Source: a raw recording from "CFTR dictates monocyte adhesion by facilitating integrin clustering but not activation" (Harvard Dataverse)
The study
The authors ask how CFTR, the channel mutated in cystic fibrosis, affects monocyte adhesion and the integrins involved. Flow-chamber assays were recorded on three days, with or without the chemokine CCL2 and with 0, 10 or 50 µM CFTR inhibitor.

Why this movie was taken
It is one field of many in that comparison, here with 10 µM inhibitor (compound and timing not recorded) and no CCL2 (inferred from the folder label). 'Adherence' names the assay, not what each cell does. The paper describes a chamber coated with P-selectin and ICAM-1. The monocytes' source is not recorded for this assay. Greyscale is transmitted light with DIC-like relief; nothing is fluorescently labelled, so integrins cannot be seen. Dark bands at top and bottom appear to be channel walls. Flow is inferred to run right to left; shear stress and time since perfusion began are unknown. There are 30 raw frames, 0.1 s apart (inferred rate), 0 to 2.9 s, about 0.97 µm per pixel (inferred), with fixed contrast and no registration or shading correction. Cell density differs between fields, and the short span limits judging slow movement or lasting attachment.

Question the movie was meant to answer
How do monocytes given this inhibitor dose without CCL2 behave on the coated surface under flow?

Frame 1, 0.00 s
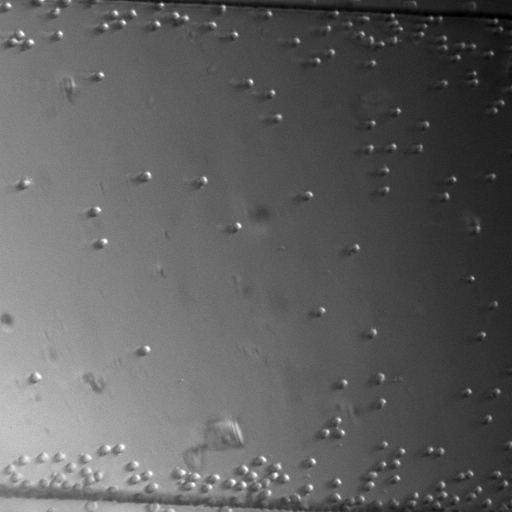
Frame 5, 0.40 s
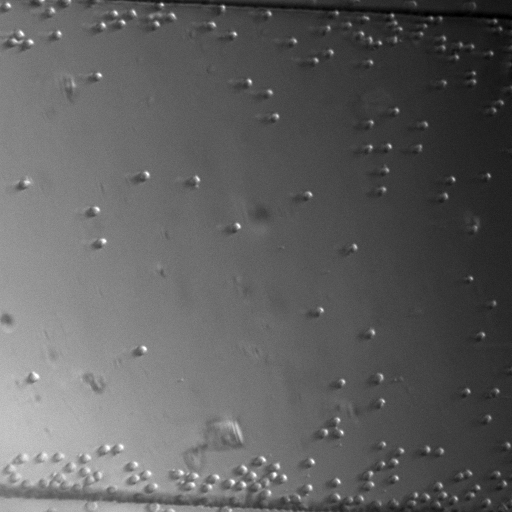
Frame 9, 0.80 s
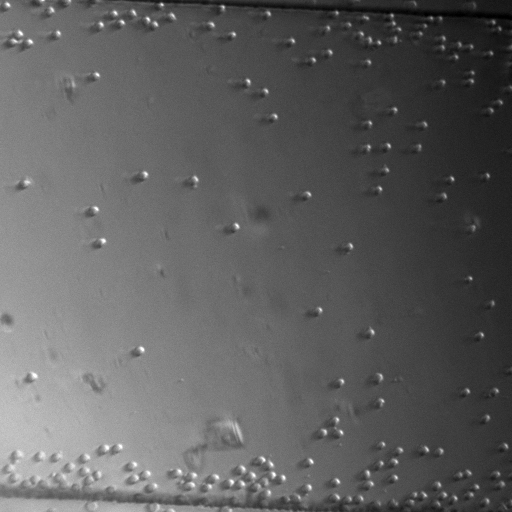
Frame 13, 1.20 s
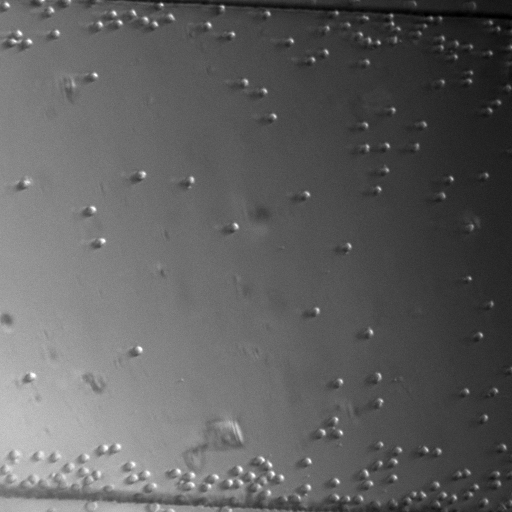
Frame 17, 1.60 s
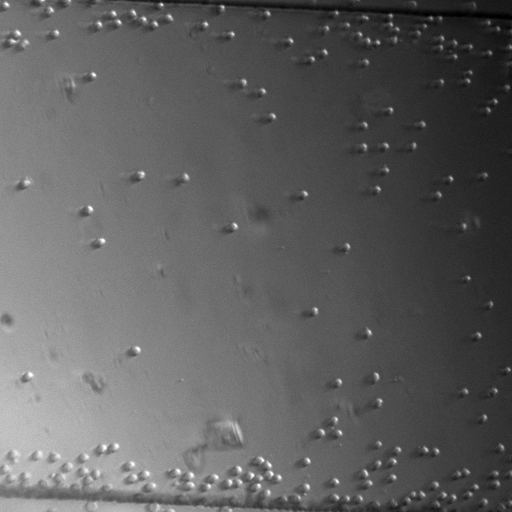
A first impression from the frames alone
A broad, slow monocyte becomes narrower and taller while it speeds up. Seen: this cell looks wider and more mottled than its neighbours at first and barely moves in the first second. From about 1.6 s its outline is narrower along the flow and taller across it, and most of its advance comes in the second half, especially after 2.0 s. The typical cell in this field does not speed up. Inference: a partly flattened or off-axis cell may be losing contact area, so fewer bonds share the load, the reverse of rolling-to-arrest. Alternatives are rotation of a non-spherical cell or of two overlapping cells, or a focus change as it lifts. The notes treat all cells as round throughout.

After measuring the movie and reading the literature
A lopsided rolling monocyte, probably not peeling off
One monocyte's bright edge narrows while the cell speeds up, but among 318 rolling cells in six movies narrowing and speeding up do not go together, so an uneven cell turning as it rolls is a likelier, though unproven, explanation than a cell losing its grip.

First, what could not be tested: neither rotation nor contact area is measured in this movie. One expected sign of rotation also failed: among moving cells, those that rolled further changed shape more in only 1 of 6 movies.

Rolling monocytes move unevenly as adhesive bonds form and break (established knowledge). The first reader picked one cell that seemed to begin broad and slow, then become narrow and fast, and suggested it was losing its grip.

Part of this is real, for this one cell. Its bright DIC crescent narrows by about 20% along the flow and turns from 68 to 80-84 degrees. It advances 3.9 px in the first half and 7.8 px in the second, a greater excess than 96% of 78 isolated tracks. A rigid copy moved along the same path gave at most 0.04 log units of shape change, against 0.27 measured, so pixel sampling did not make it. Field drift, field-wide defocus and saturation are also unlikely. Projection is the main concern: DIC relief shows one lit edge of a three-dimensional cell, so turning alone can mimic a change of shape. The 2.9 s excerpt hides any return.

Other parts fail. The crescent's starting width is average, and its area and brightness barely change.

Does narrowing release the cell? In this cell 69% of the narrowing precedes the fastest step, when half the travel is done, which fits the reader's idea. But over 318 moving cells in six movies, narrowing is unrelated to speeding up (rho -0.03, p 0.56), and 72 large changers split 15, 17, 18 and 22 among the four combinations. Shape does not predict speed (median r -0.003). The rate of shape change does, weakly, in 234 of 318 cells (median r 0.17), beyond a speed-swapping null. Of 37 far-rolling cells with a clear excursion, 20 came at least halfway back. Turning of uneven cells predicts both.

Against this, in this field the 3 static cells vary as much as moving ones, and all 8 large changes are narrowings, which I cannot explain.

I favour passive turning of an uneven cell, at about 70%; loss of contact stays near 10%. A broken tether could explain the fast step, unseen here.

The paper could not be opened; its record mentions nothing like this. Rotation tracking in rolling HL-60 cells (PMC5349612) already shows appearance repeating with each turn and uneven speed. Nothing of substance is new, and nothing here concerns CFTR. Longer recording with interference imaging of the footprint would decide.

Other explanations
A. Partly flattened cell loses contact and so speeds up: about 10%. For: within this cell narrower means faster (r -0.76), 69% of the narrowing precedes the biggest step, and in this field narrowing cells are 13 faster, 8 slower against 7 and 7 for widening. Against: over 318 moving cells rho is -0.03, p 0.56; among 72 large changers narrow+faster 15, narrow+slower 17, widen+faster 18, widen+slower 22; no loss of lobe area; no general lead (large changers, lead -0.01, lag 0.003). Contact is not imaged.
B. Two overlapping cells or an attached fragment turning: about 8%; a variant of rotation. Against: one lobe of ordinary area throughout.
C. This cell lifts or changes focus: about 7%. Peak relief rises from 1.2 to about 1.4, which lift could give; static marks exclude only field-wide focus drift.
D. Shear-driven deformation, with or without tether rupture: about 5%. Tether rupture is plausible for the fast step alone (microjumps), but tethers are invisible here.

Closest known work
Nearest: PMC5349612 (opened, passages). HL-60 cells rolling on P-selectin; internal spots repeat each turn and angular speed depends on which patch touches. Same: appearance changes with turning while speed is uneven. Differs: cell line, direct rotation tracking, many turns, no CFTR inhibitor; it says the cells are not perfectly spherical but doubts that shape is the dominant cause of uneven adhesion.
PMC4474963 (opened, passages): simulated neutrophils with a pseudopod; shape and orientation alter contact. Differs: simulation, large protrusion.
PMC4928115 (opened, passages): tether rupture gives microjumps, rolling neutrophils elongate. Differs: mouse neutrophils, high shear, side view. It cites Damiano 1996 on velocity and deformation, not opened.
PMC13685610 (opened, passages): different question.
Left as new: nothing of substance, only an instance in monocytes.

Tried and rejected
Whole-cell outline and hull: fell apart in many frames (SD about 42 px), dropped. Internal marks in a cell-frame kymograph: inconclusive. Narrowing as a cause of speed-up: no pooled effect by half-to-half change, shape level or lead/lag; the same tracks do detect the rate-speed link. Distance rolled as a predictor of total shape change: failed in 5 of 6 movies among moving cells; an earlier version including static cells looked stronger in 4 of 6. The pooled moving-versus-static p of 6e-13 is not used, since 30 of 37 static cells come from one movie. The apparent crystal-patch shift was set aside because two floor marks did not move. Checks failed on script errors. Drug and CCL2 effects were not tested.

